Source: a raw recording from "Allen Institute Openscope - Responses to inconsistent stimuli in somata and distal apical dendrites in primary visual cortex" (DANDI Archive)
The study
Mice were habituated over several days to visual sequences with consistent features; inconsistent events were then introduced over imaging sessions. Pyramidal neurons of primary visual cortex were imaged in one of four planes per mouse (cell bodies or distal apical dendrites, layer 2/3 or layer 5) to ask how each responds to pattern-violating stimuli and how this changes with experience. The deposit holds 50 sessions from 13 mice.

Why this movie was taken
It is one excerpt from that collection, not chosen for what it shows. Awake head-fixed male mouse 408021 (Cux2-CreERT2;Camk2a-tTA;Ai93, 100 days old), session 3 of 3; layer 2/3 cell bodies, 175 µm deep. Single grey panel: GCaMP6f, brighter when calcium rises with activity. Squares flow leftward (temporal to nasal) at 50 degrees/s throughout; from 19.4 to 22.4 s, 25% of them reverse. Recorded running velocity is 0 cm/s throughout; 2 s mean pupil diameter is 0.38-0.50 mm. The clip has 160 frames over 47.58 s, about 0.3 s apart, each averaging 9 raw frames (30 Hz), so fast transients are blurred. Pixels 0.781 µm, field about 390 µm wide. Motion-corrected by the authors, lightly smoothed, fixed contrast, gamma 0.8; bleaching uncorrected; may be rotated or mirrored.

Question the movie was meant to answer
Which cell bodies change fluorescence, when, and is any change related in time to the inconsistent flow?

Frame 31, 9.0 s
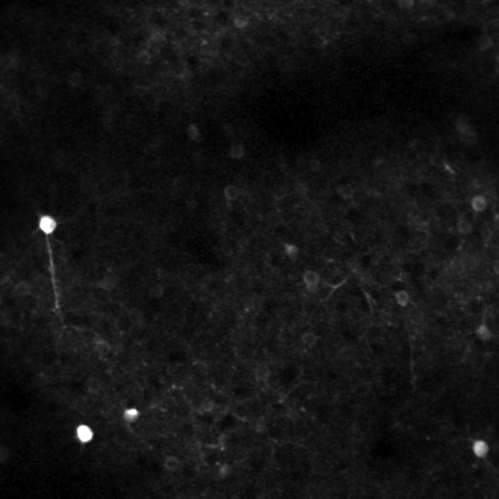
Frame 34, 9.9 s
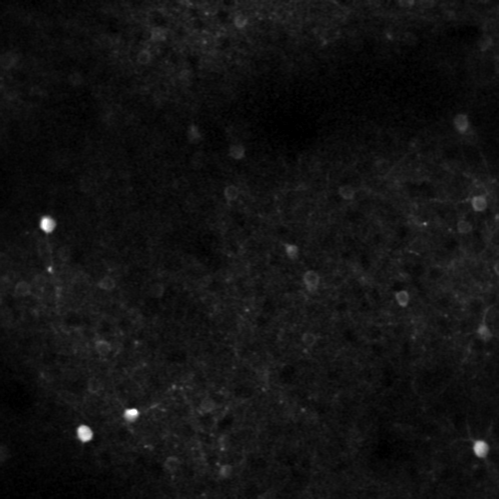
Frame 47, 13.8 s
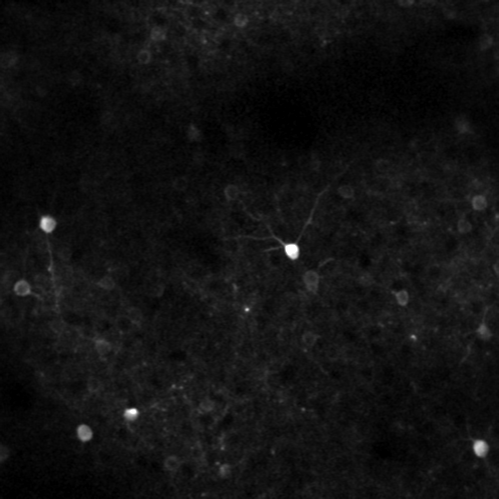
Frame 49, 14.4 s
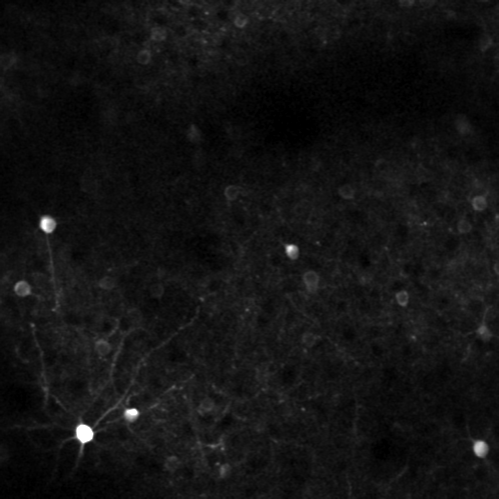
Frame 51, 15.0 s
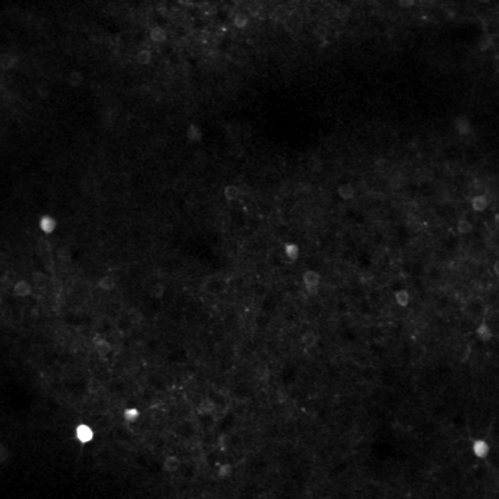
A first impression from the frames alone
Punctum often flares just after the left-side neuron's bursts, not during them. Frames and notes show the thick dendrite lit at 9.0, 15.6, 31.4 and 43.7 s. The punctum lights next at 9.6-9.9, 16.2, 31.7 and 44.9 s, a lag of about 0.3-1.2 s, often as the shaft darkens. It also lights without a preceding burst (18.3, about 25.7, 28.1 and 32.9 s), so the link is partial, and it is faintly visible at 13.5-13.8 s around another burst. The notes treat it as independent of this cell. A lag after bursts would allow recurrent feedback onto a spine, a bouton of a neuron driven after this one, or delayed local release from internal stores. Back-propagating spikes would light it together with the shaft. The mechanisms are inference; chance is possible given how often the punctum flares.

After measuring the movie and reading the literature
Flashing dot is probably another neuron's passing axon
A bright dot beside a mouse neuron's main dendrite often flashes soon after that neuron fires, but it also flashes together with pieces of a thin thread that crosses the dendrite, so it most likely belongs to another cell's axon; whether the delay is more than chance cannot be settled from nine bursts.

What came out weak or could not be run comes first. Whether the delay is real is undecided: there are only nine bursts over two sessions, and the full-session 30 Hz recording and a z-stack were unavailable. Cause and contact are untested.

A bright spot sits 2.4 µm beside the thick dendrite of one layer 2/3 neuron. Flares follow four of six bursts here within 0.3-1.2 s, and three of three in session 2, the same spot four days earlier. Pooled, the excess gives p = 0.002, which favours the first reader. But the window came from this clip. Corrected for that choice, p = 0.06 here; jittering bursts by a few seconds gives 0.047 here and 0.41 in session 2. Thirteen of 17 flares have no burst just before them, and six of 206 other spots score as well.

"Not during bursts" is not established. Lag-zero signal is not below chance (p = 0.36). Compared with 34 sham spots along the same shaft, the dot is unremarkable in five of nine bursts, borderline in one, and elevated in three, at least one of these during an earlier flare's decay. A spine would usually share burst calcium (PMC6664352), so the five, which include the two strongest bursts, speak against a spine without excluding one.

Identity is better supported. A piece 29 µm away rises at 14 of 17 flares here and 11 of 17 in session 2, with matching amplitudes; a piece 18 µm away rises at 13 and 4 of 17. Allowing for shaft, soma and a neighbouring cell, the co-active thread crosses the dendrite here, and with gaps in session 2. Distant spots, one about 300 µm off, also correlate, but their amplitudes match poorly, so they may be other fibres. The simplest reading is another cell's process, most likely an axon with a varicosity beside this dendrite. Axon rather than thin dendrite is inferred; no parent cell was found. Session 1's spot differs and tracks another cell.

Could processing create it? Averaging nine frames hides order within 0.3 s but would not by itself make later, separate flares; the dot is unsaturated. Smoothing and single-plane projection blend a crossing fibre with the dendrite, which is how it can look attached. Excerpting 48 s of a 70-minute session makes a chance sequence easy.

The source papers do not analyse such dots in this plane. Grouping axon pieces by correlation is established (PMC12121936). The claim covers one dot in one mouse.

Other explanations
1. Spine of this cell with delayed recurrent input: about 8%. For: adjacency; elevation during 3 of 9 bursts. Against: no elevation over shams in 5 of 9, including the two strongest (8.7 s; session 2, 16.2 s, shaft +56, punctum -13, partly overcorrection); synchrony with a crossing thread. If that thread contacts a spine here, spine and bouton could flare together; not separable at this resolution.
2. Store release after bursts: about 1-2%. Against: 13 of 17 flares have no preceding burst; thread pieces flare together.
3. Process of a neuron that truly follows this one (a timing rival compatible with the axon identity): about 15%. For: 7 of 9 bursts followed within 1.2 s over two sessions; pooled p = 0.002; 29 µm partner trend (jitter p = 0.11 main, 0.08 session 2). Against: window chosen on these data; corrected p = 0.06; high flare rate (0.36 per s); session 2 mean not significant; rare single-cell recruitment (PMC5911487).
4. Thin dendrite of another cell: about 10%. Session 1's spot behaves so (slow decay, r = 0.82 with a cell at x 218, y 478). Against in sessions 2-3: brief flares, thread-like pieces, no matching soma found.
5. Motion or bleed-through: about 2%. Mirror position does not flare; the punctum is unsaturated (maximum 184 and 154 of 255).

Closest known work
Nearest, opened: PMC12121936 groups disconnected axon ROIs of one neuron by zero-lag correlation in two-photon data. Same logic; differs in CA1 axons and r about 0.8, met here only by the near pieces in the main clip (0.84, 0.80), not in session 2 (0.70, 0.29). Nothing new remains except this example and an unresolved lag.
Opened: PMC6664352, review: boutons report presynaptic spikes; back-propagating spikes fill shaft and spines. PMC5911487: one stimulated L2/3 V1 cell recruits <1% of neighbours. PMC4476683: store release in spines coupled to back-propagating spikes, in slices; not isolated later flares. PMC5792425: L2/3 bouton structure; no bouton-to-crossed-dendrite timing.

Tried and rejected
Disc traces gave shaft bleed-through; replaced by a joint fit. That fit can overcorrect under a bright shaft, so sham spots were added and suppression during bursts is not claimed. An earlier wording that the dot flashes with spots 300 µm away as one axon was narrowed to the near thread, because far amplitudes match poorly. Session 1 was rejected as a replicate: its spot lies 4.7 px from the shaft, decays slowly, and 4 of 5 partner sites are unrelated; one (29 µm) has r = 0.23, just above its shifts. Whole-clip shifts alone are lenient, since flares and bursts are grouped in time; jitter and window-scan correction were added. Partners were selected in the main clip; only session 2 tests them without reselection.

